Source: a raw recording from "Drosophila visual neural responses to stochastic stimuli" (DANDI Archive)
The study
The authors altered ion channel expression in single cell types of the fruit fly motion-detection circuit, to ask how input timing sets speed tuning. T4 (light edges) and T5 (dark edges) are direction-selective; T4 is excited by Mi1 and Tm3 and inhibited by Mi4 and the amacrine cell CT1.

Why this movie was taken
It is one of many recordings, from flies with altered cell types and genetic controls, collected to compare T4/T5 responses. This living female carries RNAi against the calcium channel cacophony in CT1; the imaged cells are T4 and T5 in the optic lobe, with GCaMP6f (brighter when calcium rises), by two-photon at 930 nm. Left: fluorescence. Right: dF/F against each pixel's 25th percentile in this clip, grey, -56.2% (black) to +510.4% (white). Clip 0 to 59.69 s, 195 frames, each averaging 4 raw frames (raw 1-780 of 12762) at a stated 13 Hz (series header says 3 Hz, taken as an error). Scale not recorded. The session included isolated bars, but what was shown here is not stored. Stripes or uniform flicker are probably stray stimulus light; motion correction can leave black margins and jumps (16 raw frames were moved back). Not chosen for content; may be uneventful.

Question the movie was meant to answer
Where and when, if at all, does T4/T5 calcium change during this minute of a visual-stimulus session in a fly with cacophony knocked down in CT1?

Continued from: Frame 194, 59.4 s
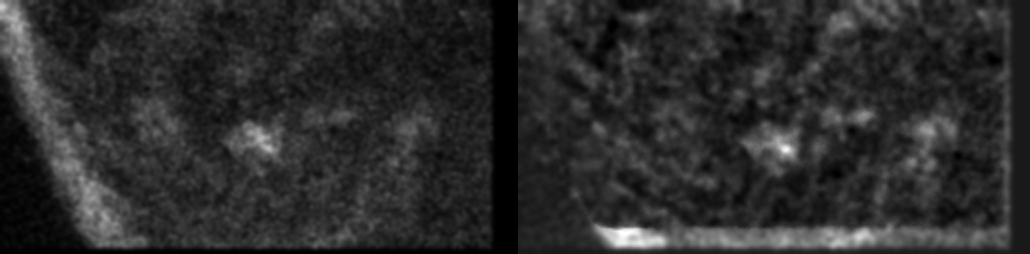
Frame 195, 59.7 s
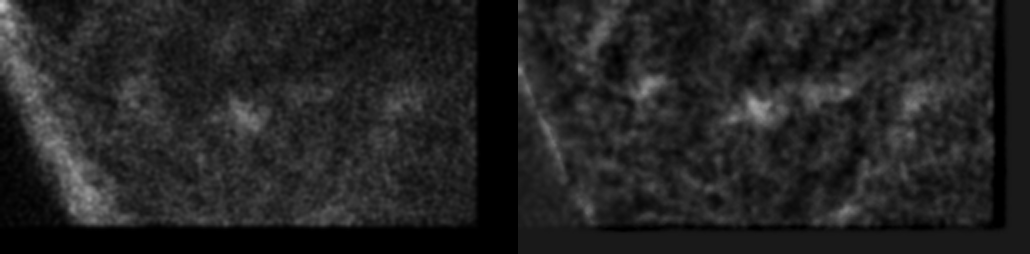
The same T4/T5 neurites stay active, with no new step toward the tissue edge. The mid-neuropil cluster, strip, far patch and tissue border have all moved the same way by similar amounts, so this is almost entirely displacement of the whole image rather than calcium passing between cells. Relative to its neighbours the cluster keeps its place but loses its bright peak in about 0.3 s, which could be calcium starting to clear as GCaMP6f decays, or blurring and loss of focus.

The patch between the cluster and edge band now stands out in dF/F, but its fluorescence hardly strengthens, so it has probably slid over pixels with a dimmer baseline, as the edge band's outer rim has. The bright border at 59.4 s shows that frame was displaced too, so I read too much into that patch's low dF/F as a sign of resting label.

The clip ends mid-response: these neurites clearly respond, sparsely and repeatedly, but CT1's contribution cannot be judged without controls and the stimulus record.

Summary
T4 and T5 read motion from differently timed inputs. For T4, Mi1 and Tm3 excite while Mi4 and CT1 inhibit, and cacophony knockdown should weaken CT1's transmitter release. Here the T4/T5 neurites rest for several seconds at a time and are crossed by four travelling calcium waves. At 11.4 to 15.7 s and 23.7 to 26 s the signal runs along the neuropil from near the tissue edge to the far side; at 33.5 to 35.7 s and 46.2 to 48 s it runs the other way. The dense edge band carries its own wave in the first and third, down its length in about 0.8 s and then back up in about 1 s, rising at least threefold, but hardly responds in the second and fourth. Stray light outside the tissue climbs during the first and third and falls during the others, so those were probably light edges and these dark edges. Slower local responses occur at 10.2 s, 18.5 to 23 s and 35 to 39.5 s, and one starts at 57.5 s.

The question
The movie answers where and when well. T4/T5 calcium changes in sweeps through retinotopic neighbours and at local sites that can be re-used, such as the central cluster at 10.2, 12.9 and 20.9 s. It is near rest at about 2 to 8.5, 26.5 to 32.6 and 50 to 57 s. The best evidence is the edge band at 12.0 to 12.9 s and 34.2 to 35.7 s, where brightness travels along a band that itself hardly moves. Diffuse dF/F during the bright phases is partly stray light. Four other flies from the same session type, two of them genetic controls, show activity peaks near 12.5, 25, 35 and 47 s, so the responses are probably locked to a shared stimulus. The exact stimulus is not stored, and one clip cannot say what CT1 knockdown changed.

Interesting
First, the edge band responds only when the screen seems to brighten, in both directions of travel, while the neuropil inside it responds to brightening and darkening sweeps. This is what T4 dendrites in medulla layer 10 and T4/T5 terminals in the lobula plate would do (T4 signals bright edges, T5 dark edges, PMC7655108). I am confident of the pattern, which recurs in another CT1-knockdown fly and in a control with the slo transgene and no target cell type; the identity is moderately likely. Labelling T4 alone and aligning to the stimulus log would test it.

Second, the far strand keeps at least half of its peak from 35.1 to 38.8 s, longer than GCaMP6f decay. Weaker CT1 inhibition is tempting, but a control fly carrying the cacophony RNAi without a target cell type has a site active for over ten seconds in the bright phase, so the knockdown is not needed for persistence. Comparing durations across many flies per genotype would test for a subtler effect.

Third, the largest image jumps, at 11.7 to 12.6 s and 24.3 s, fall within two of the waves. The edge band stays in place, so the travelling signal may have misled the motion correction rather than the fly having moved. Confidence is low to moderate. A calcium-independent reference channel and behaviour tracking would separate these.

